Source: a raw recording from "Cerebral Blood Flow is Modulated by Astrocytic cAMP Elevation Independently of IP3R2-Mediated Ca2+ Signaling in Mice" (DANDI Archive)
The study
Astrocytes wrap the brain's blood vessels. The authors ask whether raising cAMP in mouse cortical astrocytes changes vessel diameter, and whether that needs calcium release through the IP3 receptor type 2. bPAC, a bacterial enzyme that makes cAMP under blue light, is expressed in astrocytes by AAV.

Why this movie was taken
It is one of many recordings of bPAC and control mice, awake or anaesthetised; nobody chose it for what it shows, and it may be uneventful. Here an awake 10-week-old male C57BL/6j bPAC mouse gets a 1 s blue-light pulse. Somatosensory cortex is seen from above with a one-photon macroscope; single cells are not resolved. A red astrocytic calcium indicator brightens as calcium rises; vessels are dark. Left: fluorescence. Right: smoothed brightness change from the first 14 s (mid-grey none, white brighter, black dimmer; black to white is -22.6% to +22.6%). The clip runs 0 to 89.4 s, 150 frames about 0.6 s apart, each averaging 3 raw frames. Blue light is on from 14.2 to 15.2 s; the even flash then is light leaking into the camera. Blood volume, movement and bleaching also change brightness; motion and bleaching are uncorrected. Spatial scale not recorded; the picture may be rotated or mirrored.

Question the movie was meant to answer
Does astrocyte calcium signal, or the appearance of the vessels, change after the blue-light pulse, and if so when, where and for how long?

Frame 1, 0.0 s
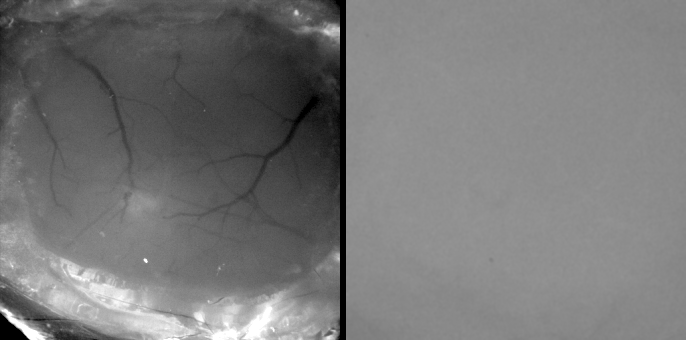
Astrocytes tile this cortex in an awake mouse, and their endfeet wrap its arterioles, capillaries and venules. The branching pial vessels look dark because haemoglobin absorbs light; from shape alone I cannot say which are arteries and which are veins. Vessel calibre depends on the tone of contractile mural cells, smooth muscle on arterioles and pericytes on capillaries, which neurons, neuromodulators and astrocytes can all influence. The calcium indicator reports pooled cytosolic calcium from many astrocytes, including their fine processes. A brighter patch beside the lower end of one vessel trunk probably marks denser indicator expression, perhaps near an injection site, rather than a local calcium event, because the change map shows nothing there.

The experiment will use blue light to make bPAC produce cAMP inside astrocytes. In other work astrocytic cAMP drives PKA signalling and metabolism; whether it also releases calcium through IP3R2, and so alters vessels, is the question here.

For now the system is at rest, before the pulse. The change map is nearly uniform, with no calcium wave or hot spot and no vessel outlined. It sits slightly above mid-grey, so the signal starts a little over its baseline mean, which slow bleaching or a small brain-wide fluctuation could explain.

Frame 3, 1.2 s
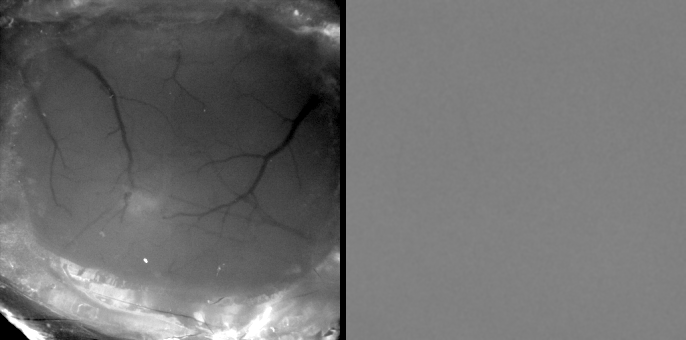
The astrocyte network still looks to be at rest, but the clip seems to open on the end of a small fluctuation. The pooled signal loses 2-3% in a little over a second, slightly more on the left than in the upper right, and settles close to its baseline mean with no patch, front or vessel pattern. The clip starts about 50 s into the recording, so lamp settling or the indicator's first adjustment to excitation light is unlikely, and other bPAC recordings cut the same way do not share the fall. The tail of a cortex-wide calcium or blood-volume fluctuation, perhaps linked to arousal, fits better, although the non-brain rim dims a little too, as scattered light or a lamp change would make it do.

This fall is too quick for the slow bleaching I suggested earlier. The pial vessels keep the same visible width, so there is no sign of a change in mural-cell tone. bPAC has not yet been driven by the pulse.

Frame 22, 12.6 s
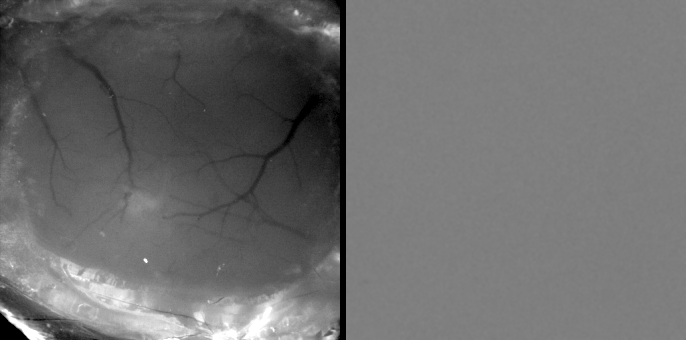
The astrocytes stay near rest through the last seconds before the pulse, with one small cortex-wide fluctuation. The pooled signal sinks to about 1% below its mean by 6 s, rises to 1.3% above it at 8.4 s, and is back below the mean by 10 s, almost evenly over the whole cortex and without a front. The pial vessels take part slightly: they lighten by about 0.5% more than the tissue during the rise and look faintly darker around 10 s. A small swing in blood volume, as in slow vasomotion, could do both; a brief arousal-linked calcium rise could contribute. In other awake mice, locomotion or startle releases noradrenaline and raises calcium across nearly all astrocytes in view (PMC9352348), and nothing that large shows here. Small asynchronous events in fine processes could still be occurring, averaged out at this resolution.

The vessels keep their width and position. This gives a fairly quiet baseline, but later swings of about 2% need no pulse to explain them.

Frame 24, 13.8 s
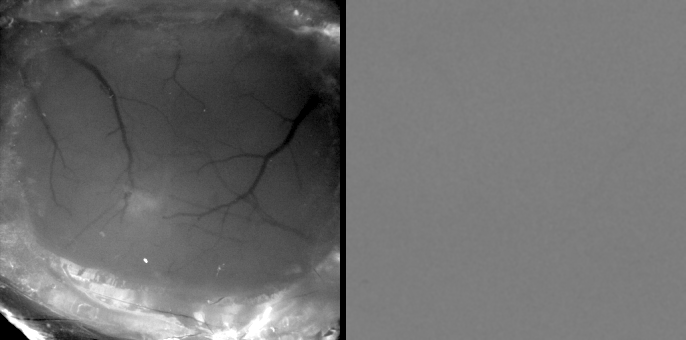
The astrocytes have not visibly changed, and this is the last view of them before the blue light arrives. The pooled calcium signal stays within about 1% of its baseline mean, drifting evenly across the cortex with no patch, front or vessel pattern. The pial vessels also keep their visible width, so mural-cell tone looks steady, although a diameter change of a few percent, especially in the thin branches, could go unseen at this scale.

The value of this interval is timing. No calcium rise or vessel change is already under way that could later be mistaken for a response to the pulse. bPAC has some activity in the dark in other work, so the astrocytes' resting cAMP may not be strictly normal, but this indicator cannot report cAMP directly.

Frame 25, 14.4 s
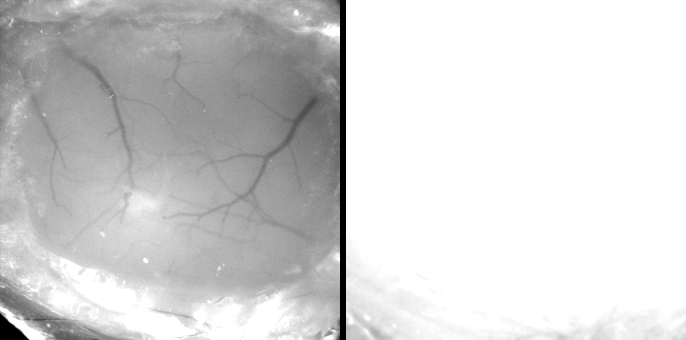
The blue light is now on, so bPAC in the astrocytes should be converting ATP to cAMP. That is inferred, because nothing here reports cAMP. The calcium indicator cannot be read during the pulse: the whole cortex brightens within one frame, beyond the +22.6% limit of the change map and well into the non-brain tissue at the rim. Light leaking into the camera explains this; a calcium rise hidden beneath it cannot be excluded.

The pial vessels keep their courses and visible widths. Thin branches stand out better, probably because haemoglobin absorbs blue light strongly, so this is not evidence of dilation. The patch beside the vessel trunk also stays brighter than its surroundings in the added light, so autofluorescent or scattering tissue, perhaps an injection scar, is now a fair alternative to dense indicator expression.

Some red calcium indicators brighten for a time after blue light without any calcium change, so an immediate afterglow will need caution.

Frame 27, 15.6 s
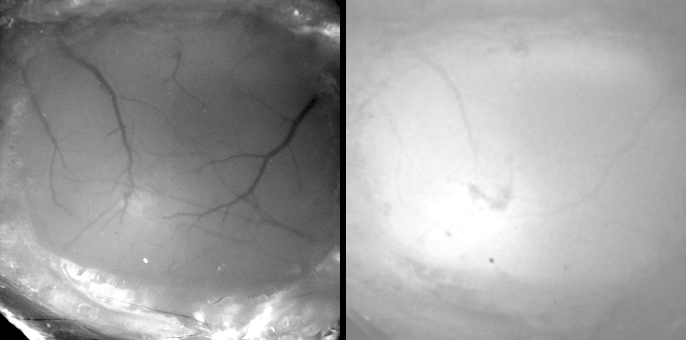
Once the blue light has ended, the astrocyte network gives a raised signal across the whole cortex. The rise is about 21-24% around and below the left vessel trunk, near the map's limit, and still 10-13% in the centre and on the right. The non-brain rim is up by about 4-9%, less than the cortex; scattered fluorescence could do that, so lingering leak is unlikely to explain most of the cortical rise. The gradient probably follows indicator expression, blue-light strength, or both. Astrocyte calcium may have risen, through IP3R2 or otherwise, but so early a signal could equally be blue-light photoactivation of the red indicator; a signal that builds or persists for seconds would favour calcium.

The larger vessels appear as lines of weaker gain, as expected of blood without indicator. Their width is unchanged, so mural cells show no response yet. The bright patch beside the trunk responds almost as strongly as its neighbours, and only a thin crescent along it gains less, about 17% against 22%. The patch therefore contains responsive astrocytes, and a small scar or uneven expression could account for the crescent.

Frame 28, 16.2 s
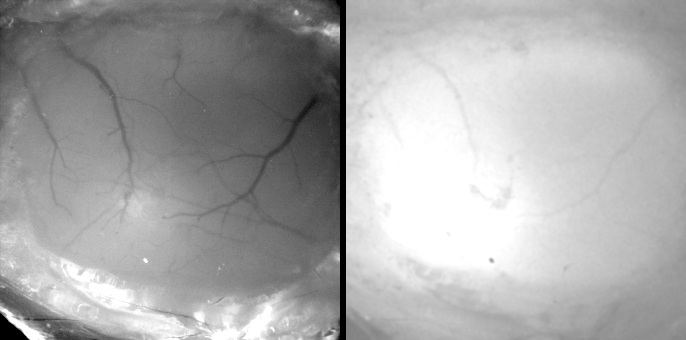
Astrocyte calcium is now probably rising across the cortex: the indicator signal is still climbing about a second after the blue light ended. A photoactivated indicator should be fading by now; in R-GECO1 that state decays with a half-life of 0.6-0.9 s (PMC3586699), though the indicator here is not named. The build-up weakens that explanation without removing a photochemical share. It does not by itself point to bPAC. One control mouse given the same pulse climbs over the same second, to about 15%, so a light-evoked arousal or startle response is a serious alternative to bPAC-made cAMP, and this recording alone cannot test IP3R2.

The gain is strongest around the lower end of the left vessel trunk, about 25%, where a larger area now exceeds the map's limit. The centre reaches about 16% and the right 13-15% at the same time, so this is a graded, near-synchronous rise rather than a spreading wave. The rim also rises to 6-11%, probably by scattered light.

The pial vessels keep their width, so the astrocyte signal leads any vascular response.

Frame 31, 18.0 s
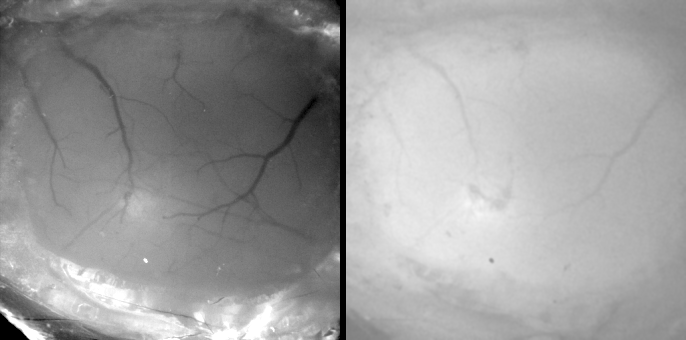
The astrocyte calcium signal peaks at about 16.2 to 16.8 s, then falls across the whole cortex. By 18.0 s it is down from about 25% to 18% above baseline on the left and from 13-15% to about 10% on the right, and only a small area beside the bright patch at the lower end of the vessel trunk stays near the map's limit. If this is calcium, pumps are probably now clearing it from the cytosol faster than stores release it. Fading photoactivation of the indicator could add to the fall, and extra blood absorbing light could exaggerate it. cAMP may well outlast this peak, but nothing here reports it.

The right-hand vessel tree now stands out more strongly even though the surrounding gain has dropped: its trunk darkens relative to the tissue most at 17.4-18.0 s, about a second after the tissue peak. More blood in the pial vessels could cause this. A control mouse shows the same delayed darkening after the same pulse, so it need not involve bPAC. The trunks' widths stay within about 2% of baseline, so no dilation is resolved.

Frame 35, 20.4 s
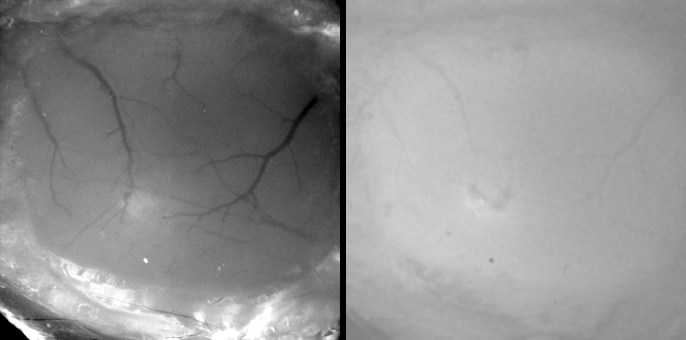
The astrocyte calcium signal falls in steps, with no travelling front, and remains well above baseline about 5 s after the blue light ended. The fall almost stops between 18.6 and 19.8 s, then resumes. Tissue around the lower part of the left vessel trunk goes from about 18% to 13% above baseline, while the upper central and right cortex falls to about 7-8%. The pause suggests that calcium release briefly kept pace with the pumps, or that a small fluctuation was riding on the decay. A photoactivated R-GECO-type indicator should mostly have faded by now (PMC3586699), and a control mouse is already within about 3% of baseline at this delay, so lasting astrocyte activity driven by bPAC becomes more likely. Regional expression or blood volume could still shape the left-right difference.

The right-hand vessel tree fades to a thin trace, and the pial vessels keep their width to within about 3%. This weakens the idea of a building dilation; a small, brief one remains possible. The crescent of low gain beside the bright patch stays fixed, which fits a scar or uneven expression better than a moving calcium event.

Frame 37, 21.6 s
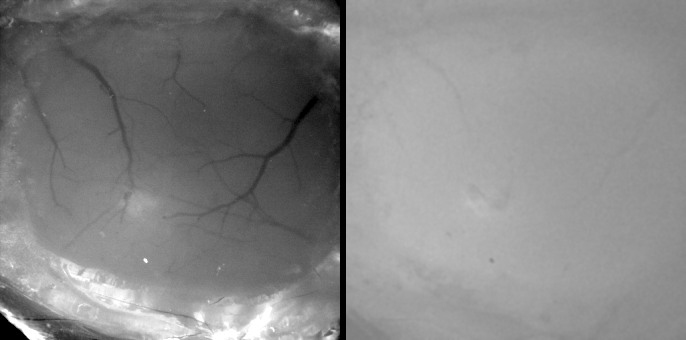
The astrocyte calcium signal leaves its brief shoulder and falls quickly over this 1.2 s, nearly in step across the cortex. The lower left drops from about 13% to 9% above baseline, and the upper central and right cortex from 7-8% to about 4-5%. Simple calcium clearance, or fading of a photoactivated indicator, should slow steadily as baseline approaches, so a shoulder followed by a steeper fall suggests something is added. Calcium release may have held up the shoulder and now be shutting off while the pumps keep working, or tissue blood volume may be rising, with haemoglobin absorbing more light. A brief brain-wide fluctuation or movement is also possible, and this one channel cannot separate these.

The traces of both vessel trees fade along with the tissue gain, as expected where blood carries no indicator, and the pial vessels keep their visible width. Large-vessel dilation therefore still has no support, although small changes in arterioles or capillaries could go unseen.

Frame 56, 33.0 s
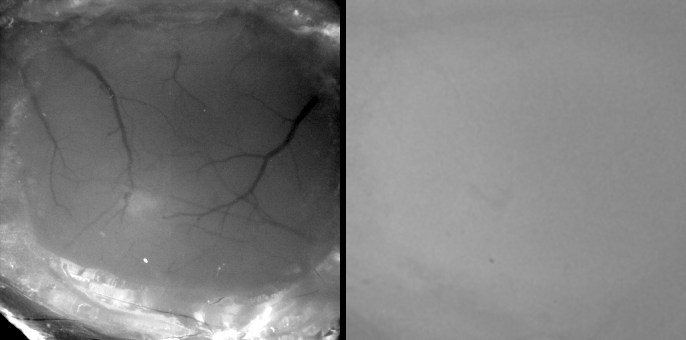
The astrocyte calcium signal settles into a slow, uneven decline and is still above baseline almost 18 s after the blue light ended. The lower left cortex goes from about 9% to 6% above baseline, and the right from 4-5% to 2-3%. The steep fall at 21.6 s did not continue. The persistent tail could be low-level calcium release under lingering cAMP. Slow recovery of a photoactivated indicator is a weaker fit, because R-GECO1 recovers within seconds (PMC3586699) and a control mouse is at or just below baseline by 22-27 s.

Small rises interrupt the decline, at about 24, 28.2 and 31.2 s. The last two are the larger, about 1.5% and 2.4%, and occur across the cortex with a slight bias toward the left, where the response to the pulse was strongest. With no front or local source, they could be arousal-linked calcium rises or blood-volume changes, and I would not count them as a second response.

The brighter spot beside the patch fades, leaving the crescent as a fixed low-gain zone. The pial vessels keep their width, with only faint traces in the change map.

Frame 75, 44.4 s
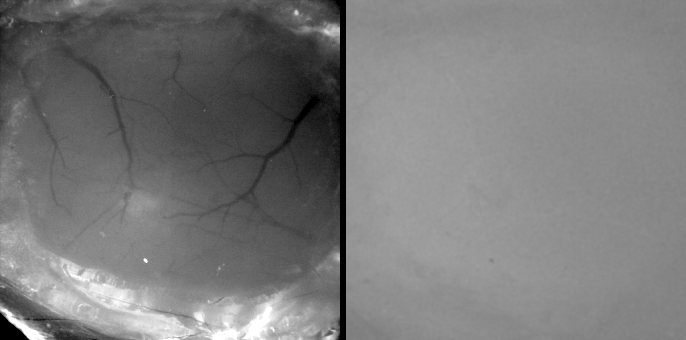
The astrocytes keep a low residual signal rather than returning to baseline: the lower left cortex is still about 5% up and the right about 2%, nearly 30 s after the blue light. The decline between rises is now slow, which could mean weak calcium release under lingering cAMP; a photochemical remnant lasting this long is less likely.

On this tail the astrocyte signal rises again, building from 36.6 s, peaking near 38.4 s about 4% higher on the left and 3% on the right, and gone by 40.2 s. A smaller rise follows at 42.0 s. The 38.4 s rise has nearly the same left-weighted pattern as the response to the pulse, and the crescent and rim gain less, so lamp drift is unlikely. Recurrent calcium fluctuations in the responsive astrocytes are plausible, perhaps from arousal, though blood-volume changes remain possible; the small rise before the pulse was more even across the cortex.

A faint bright line appears along the left vessel trunk around 37 s. Slight narrowing could expose such an edge, but so could small movement; vessel width is unchanged.

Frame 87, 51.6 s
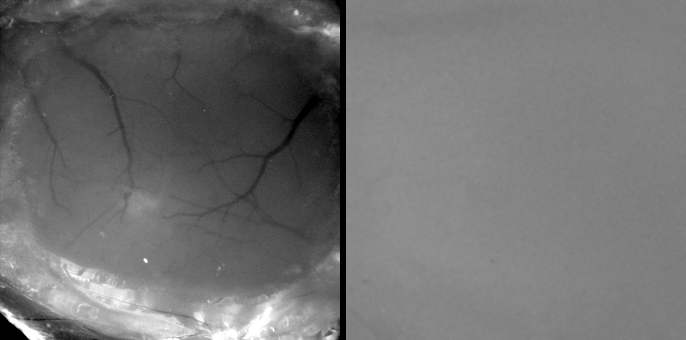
The astrocyte signal is nearly back at baseline by 51.6 s, about 36 s after the pulse, with the left cortex about 2% up and the right within about 0.5%. It gets there unevenly: the left falls to about 2.7% by 45.6 s, where the right is already within 1%, climbs to about 6% at 49.2 s, then drops within about 2 s. The 44.4 s value was therefore probably riding on a fluctuation.

Rises recur irregularly, every 3-7 s or so, without a front or local source. Arousal-linked calcium fluctuations remain possible: the 49.2 s rise is still left-weighted like the response to the pulse, and the crescent's smaller gain argues against simple lamp drift. However, faint bright lines along the vessel trunks appear near the 49.2 s peak, which would also fit slow vasomotion: slight constriction leaves less absorbing blood, so tissue brightens. Small movement could produce such lines too. Vessel width is unchanged, so neither sustained dilation nor constriction is supported.

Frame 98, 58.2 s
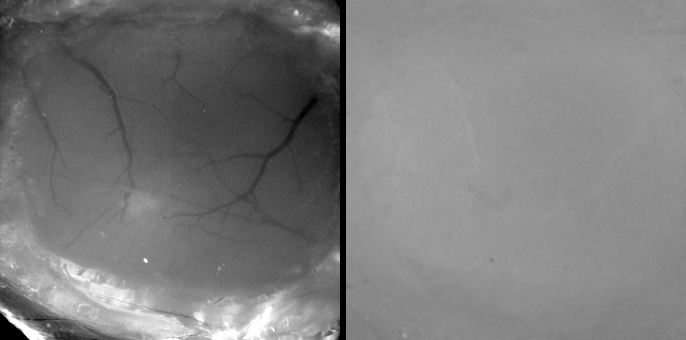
The cortical signal climbs again instead of staying near baseline, so the low value at 51.6 s was probably the trough of a fluctuation, not full recovery. By 58.2 s the left cortex is roughly 4-5% up and the right about 3-4%, rising together with no front or local source. The rise no longer follows the left-weighted pattern of the response to the pulse: the upper right gains about 3%, slightly more than the lower left. Residual bPAC-driven calcium is therefore a poor explanation for it, and a shared change in blood volume or arousal fits better.

The vessels take part more clearly. Both the left trunk and the right-hand tree brighten slightly more than the surrounding tissue at 55.2-55.8 s, mostly lose this at 57.0 s, and regain some by 58.2 s. Mural cells may be constricting slightly and rhythmically, as in slow vasomotion, leaving less absorbing blood. A sideways shift should pair bright edges with dark ones, which I cannot see, and a loss of focus should broaden the vessels, which keep their width. Any constriction this late cannot be tied to the pulse.

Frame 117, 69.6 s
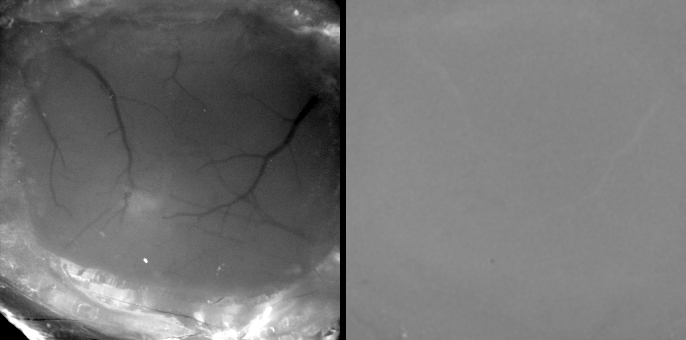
The cortex goes through its largest late rise, then falls almost to baseline. The signal peaks around 59.4-60.6 s at about 6-7% both on the left and in the upper right. This rise is strongest in the upper right, where the response to the pulse was weak, so it is unlikely to be a return of the bPAC-driven astrocyte signal. It declines slowly to 3-4% by 67.8 s, then drops to 1-2% by 69.6 s, nearly in step everywhere and with no front.

The vessels brighten along with it: both trunks, the thin far-left vessel and an upper central branch outgain the tissue. The trunks stay lighter by about 1% from 58.8 to 67.8 s and by about half that at 69.6 s. Reduced blood volume through slight, shared mural constriction could lighten both vessels and tissue, so this rise need not be astrocyte calcium.

Movement also contributes: the rim and the small bright speck show paired light and dark edges, clearest at 66.0 s, from a sideways shift of only a few percent of a trunk's width. The trunks' widths stay within about 2-3% of baseline. The crescent fades with the tissue rise, as a fixed low-gain zone would.

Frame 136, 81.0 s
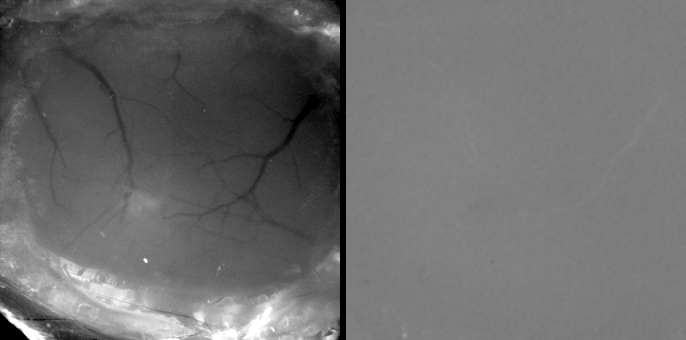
The astrocyte signal has settled near its pre-pulse baseline across the whole cortex, about a minute after the blue light. It falls from 1-2% above baseline at 69.6 s to within about 1% by 72-75 s and stays there through 81.0 s, apart from a slight lift around 76.2 s, no larger than the wobbles before the pulse. The larger rises of 49-62 s have not recurred. Whatever sustained the tail, probably residual calcium release, has run down; whether cAMP has too cannot be seen.

The pial vessels have not returned quite so fully. The right-hand trunk stays about 0.5-1% lighter than the tissue throughout, strongest at 76.2 s, while the left trunk's trace is weaker and comes and goes. The tissue barely changes, so this need not follow astrocyte calcium. A slightly lower blood content from mural tone, or slight bleaching of the surrounding tissue, would fit; vessel width shows no clear change.

The tissue at the bright patch sits slightly below its immediate neighbours, but the upper and right cortex is equally close to baseline or just under it, so nothing distinctive is happening there.

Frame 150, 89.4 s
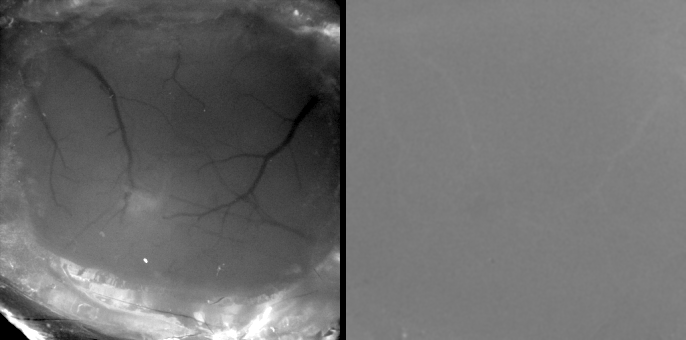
The cortex makes one more small excursion and ends at baseline. The signal rises about 2-2.5% by 84.6 s, nearly evenly and slightly more on the right, without a front, returns by 86.4 s and dips about 1% below baseline at 88.2 s. A slight shift of the brain at 82.8 s accompanies its start. The even pattern differs from the left-weighted response to the pulse.

Both vessel trunks and the far-left vessel outgain the tissue at 84.0-84.6 s; these traces weaken by 86.4-88.2 s and partly return at 89.4 s with the tissue still near baseline. Slight vasomotion changing blood content, or small movement, would explain this without astrocyte calcium.

Overall, the cortex-wide signal peaks 1-2 s after the pulse, strongest around the lower left trunk, with an uneven, left-weighted tail of about 35 s. A control mouse also shows an early peak, smaller and over within about 7 s, so the tail is the better sign of a bPAC effect; calcium release probably sustains it. No sustained change in pial vessel width is visible, though changes of a few percent could be missed. More controls and IP3R2-deficient mice are needed to assign the mechanism.

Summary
Astrocytes wrap cortical vessels with their endfeet and can influence mural-cell tone. Blue light should make bPAC produce cAMP inside them, though nothing here reports cAMP. Before the pulse, the pooled calcium signal fell 2-3% in the first second or so, then stayed within about 1.4% of its mean, with one small cortex-wide rise at 8.4 s. Light leak hid the cells during the pulse (14.2-15.2 s). At 15.6 s the signal was raised across the cortex. It kept climbing to a peak at about 16.2-16.8 s, about 25% around the lower left vessel trunk and 13-16% elsewhere, with no travelling front. It fell in steps, to about 13% on the left and 7-8% on the right by 20.4 s, and left a slow, left-weighted tail interrupted by brief rises, notably at 31.2, 38.4 and 49.2 s. A later rise peaking near 60 s, 6-7%, was strongest in the upper right and came with brightening along the vessels. The signal was near baseline from about 72 s, apart from small excursions.

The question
The movie answers this partly. The astrocytic signal clearly changes: it is up by the first readable frames (15.6 s), peaks at 16.2-16.8 s, is strongest at the lower left, and stays raised for about 30-36 s, the right nearing baseline at 45.6 s and the left at 51.6 s. One control mouse given the same pulse also peaks at 16.2-16.8 s, at about 15%, but is back at baseline by 22 s. The early peak is therefore not specific to bPAC and may include light-evoked arousal or photoactivation of the indicator. The lasting tail, also present in three other bPAC recordings, is better evidence for bPAC. The pial vessels show no clear width change; the two main trunks stay within about 4% of baseline, no more than the drift in the control. They look darker relative to tissue at 17-19 s, as in the control, and slightly lighter after 54 s. Small movement contributes at 60-66 s. Smaller branches could change unseen. cAMP as cause and any need for IP3R2 remain untested here.

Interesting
1. The rises on the tail at 28-49 s are mostly left-weighted like the response to the pulse, but the one near 60 s is reversed and strongest in the upper right. The first may be calcium fluctuations in responsive astrocytes, the second blood volume, arousal or movement. Confidence is moderate for the patterns and low for the causes; a control mouse has spontaneous rises of 20% or more. Pupil and locomotion tracking with a calcium-independent channel would test it.

2. Both vessel trunks stay lighter relative to tissue late on, by about 1% at 59-68 s and roughly half that afterwards, without a clear width change. Another recording of this mouse shows the same, and one control does not. A slight fall in blood content through mural tone is possible. Confidence is low, since bleaching and movement are uncorrected. Motion-corrected two-photon diameter measurements with a plasma dye would decide.

3. The crescent beside the bright patch gains about a fifth less than its surroundings (20% against 25% at the peak) and keeps its position. Scarred tissue or poorly expressing astrocytes could explain it. I am fairly sure of the lower gain, but not of its cause. Histology for GFAP, indicator and bPAC would tell.

